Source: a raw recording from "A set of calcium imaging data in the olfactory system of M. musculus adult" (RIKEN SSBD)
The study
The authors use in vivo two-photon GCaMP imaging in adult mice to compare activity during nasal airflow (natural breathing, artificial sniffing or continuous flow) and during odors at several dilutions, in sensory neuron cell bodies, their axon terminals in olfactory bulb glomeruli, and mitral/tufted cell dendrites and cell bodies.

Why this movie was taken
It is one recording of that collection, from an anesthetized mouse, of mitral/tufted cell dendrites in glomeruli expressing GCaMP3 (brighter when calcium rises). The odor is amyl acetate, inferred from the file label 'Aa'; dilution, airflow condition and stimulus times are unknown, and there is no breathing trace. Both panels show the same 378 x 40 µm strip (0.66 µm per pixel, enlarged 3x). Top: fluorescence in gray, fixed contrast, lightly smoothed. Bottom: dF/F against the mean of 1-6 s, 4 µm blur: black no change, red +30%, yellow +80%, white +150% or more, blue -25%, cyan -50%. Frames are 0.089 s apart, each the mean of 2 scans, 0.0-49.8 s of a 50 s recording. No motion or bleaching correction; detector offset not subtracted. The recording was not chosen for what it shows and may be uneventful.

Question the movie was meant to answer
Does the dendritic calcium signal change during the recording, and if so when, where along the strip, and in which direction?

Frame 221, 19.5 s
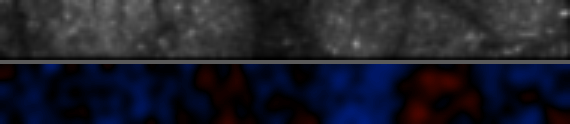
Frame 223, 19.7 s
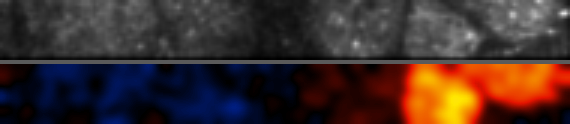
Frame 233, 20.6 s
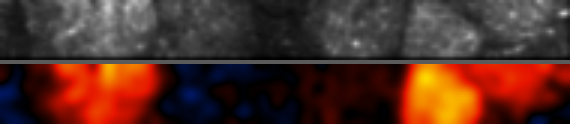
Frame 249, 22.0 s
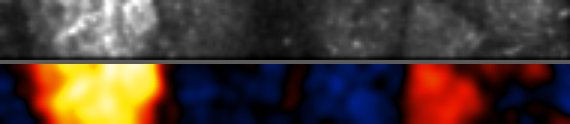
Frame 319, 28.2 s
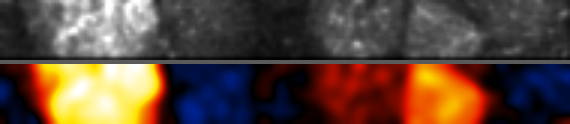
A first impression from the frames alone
Three neighbors locked to the same pulses take opposite paths: fading, holding and late recruitment. Seen: the partner falls from about 67% peaks to about 15-20% by 22-25 s and is barely visible at 25.6-28.4 s; the stronger one dips and recovers to 80-90%; the bright-punctum field grows to 30-35% only after 23.3 s. All share pulse timing and stop at 29.2 s. Inference: with one breath rhythm and one offset, gain must change separately in each glomerulus through receptor adaptation, facilitation or presynaptic inhibition.

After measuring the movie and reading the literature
Neighboring smell units change strength differently during one odor
During one roughly ten-second odor response in one mouse, three neighboring smell-processing units pulsed together, probably with breathing, but one faded, one dipped and recovered, and one grew stronger late, a kind of diversity already published for these cells.

The cause cannot be tested here: there is one trial, no breathing trace, no sensory-terminal imaging and no drug. What can be tested is whether three neighboring glomeruli change strength differently during one odor response. They do.

From 19.6 s all three pulsed at about 1.9 Hz, near the weaker 1.84 Hz rhythm before odor and therefore probably breathing. They stayed roughly in phase for 19 cycles and stopped together after 29.2 s.

The partner's pulse amplitude fell from 0.50 to 0.21 by the fifth to seventh pulses and 0.16 at the end. It never fell silent: 19 of 19 pulses exceeded its off-odor 95th percentile. The strong glomerulus dipped from 0.72 to 0.47 near 22 s and recovered to 0.66. The bright-punctum glomerulus grew late: 9 of its last 9 pulses passed its off-odor threshold. Its start is less clear than the reader stated. Two of its first four peaks exceeded the pre-odor maximum, but by pulse amplitude none of the four passed the threshold. A weak early response followed by a lapse is likely, not secure.

Relative to the strong glomerulus, the bright-punctum one gained and the partner lost in 12 of 12 combinations of region, gamma and amplitude method. Averaging of scans and sampling phase would scatter amplitudes by only about 4%; shifts were a fraction of a pixel, and silent regions showed no matching rise.

So a single gain common to all three fails. But separate gain in each glomerulus is not required. The bright-punctum and strong glomeruli share a dip and breath-to-breath variation (r=0.57 to 0.78), and two components describe nearly all the amplitude variation. A shared rise in drive, for example deeper breaths, with strong adaptation in the partner and partial adaptation in the strong glomerulus would look the same without any facilitation. Receptor adaptation, presynaptic inhibition and circuit inhibition remain untested.

The nearest paper, Moran et al. (PMC8059884), already reports adapting, sustained and facilitating responses across inhalations in different glomeruli for the same odor, in mitral/tufted tuft glutamate and calcium, correlated at r=0.87 under anesthesia. It also reports that higher concentrations increase adaptation in strong glomeruli and recruit slow responses in weak ones. I lean to input dynamics on that basis, at about 65%; postsynaptic circuits also shape adaptation.

The source paper was not found in the open collection, so whether it plots these traces is unknown. At most, the early response, lapse and regrowth of one glomerulus in one trial is left as new.

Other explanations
1. Breath depth or odor delivery alone: rejected as sole cause by the opposite C/D and E/D trends. A shared change in breath depth or delivery plus glomerulus-specific adaptation is NOT excluded, and may explain the 22 s dip and part of C's growth (about 40% as a contributor).
2. Postsynaptic or interglomerular inhibition: C and D dip as the left glomerulus rises, and a silent neighbor drops about 12%; but C and D recover while the left glomerulus is at maximum. About 20% as main source; blocking postsynaptic activity reduces adaptation across inhalations.
3. GCaMP3 nonlinearity: could exaggerate C's growth or compress D; cannot make E fall far below its own earlier peaks. About 10% as a major part of C's growth.
4. Spill-over or out-of-focus signal: about 5%. The bright neighbor was brighter early than late, C is negative near 22 s while D stays about +75%, C's early phase-locked map matches its late map (r=0.80), and its far third grows too. The r=0.80 is weaker evidence than it looks, because all C maps also follow its resting brightness (0.69-0.81), and the C-D correlation could include some spill.
5. Motion, focus, bleaching, averaging, display: under 3%.
6. Trial-to-trial chance in the trajectories: untestable with one trial.

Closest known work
NEAREST: PMC8059884 (Moran et al. 2021, eNeuro; opened). SAME: in anesthetized mice, different glomeruli show adapting, sustained and facilitating responses over successive inhalations of the same odor, in mitral/tufted tufts, in glutamate and in jRGECO1a calcium. Higher concentration gives more adaptation in strongly responsive glomeruli and late recruitment in weak ones (awake, glutamate). DIFFERENT: artificial inhalation in the anesthetized data, 2-4 s odors, averaged trials, other indicators. LEFT AS NEW: at most the weak early response, lapse and regrowth in 1 glomerulus; not matched in the passages read.
PMC8578712 (opened): same slow diversity in glutamate input; blocking postsynaptic activity reduces adaptation.
PMC11908152 (opened): heterogeneous tuft responses including isoamyl acetate, modelled with inhibition; concerns concentration rather than time.
PMC6597857 (opened, word search had no match): abstract concerns single inhalations.
PMC4585128 (not opened; abstract): habituation after 30 s odor reflects reduced peripheral input.
PMC6666444 (Lecoq 2009; could not be opened): title indicates peripheral adaptation.

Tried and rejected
Motion, spill-over, clipping, sampling phase, region choice and gamma were tested and do not explain the trends. An uncentered singular-value analysis (first component 93%) was misleading and was replaced by the centered one. Against the reading: 0 of 4 early C pulses pass the amplitude threshold; C/D correlation; D shows no overall trend (rho -0.22, p=0.37) and E's decline after 22 s alone is only suggestive (rho -0.49, p=0.07), so most of E's fall is in the first five pulses. The left glomerulus pulses in near antiphase (167-176 deg) but lies outside this finding.

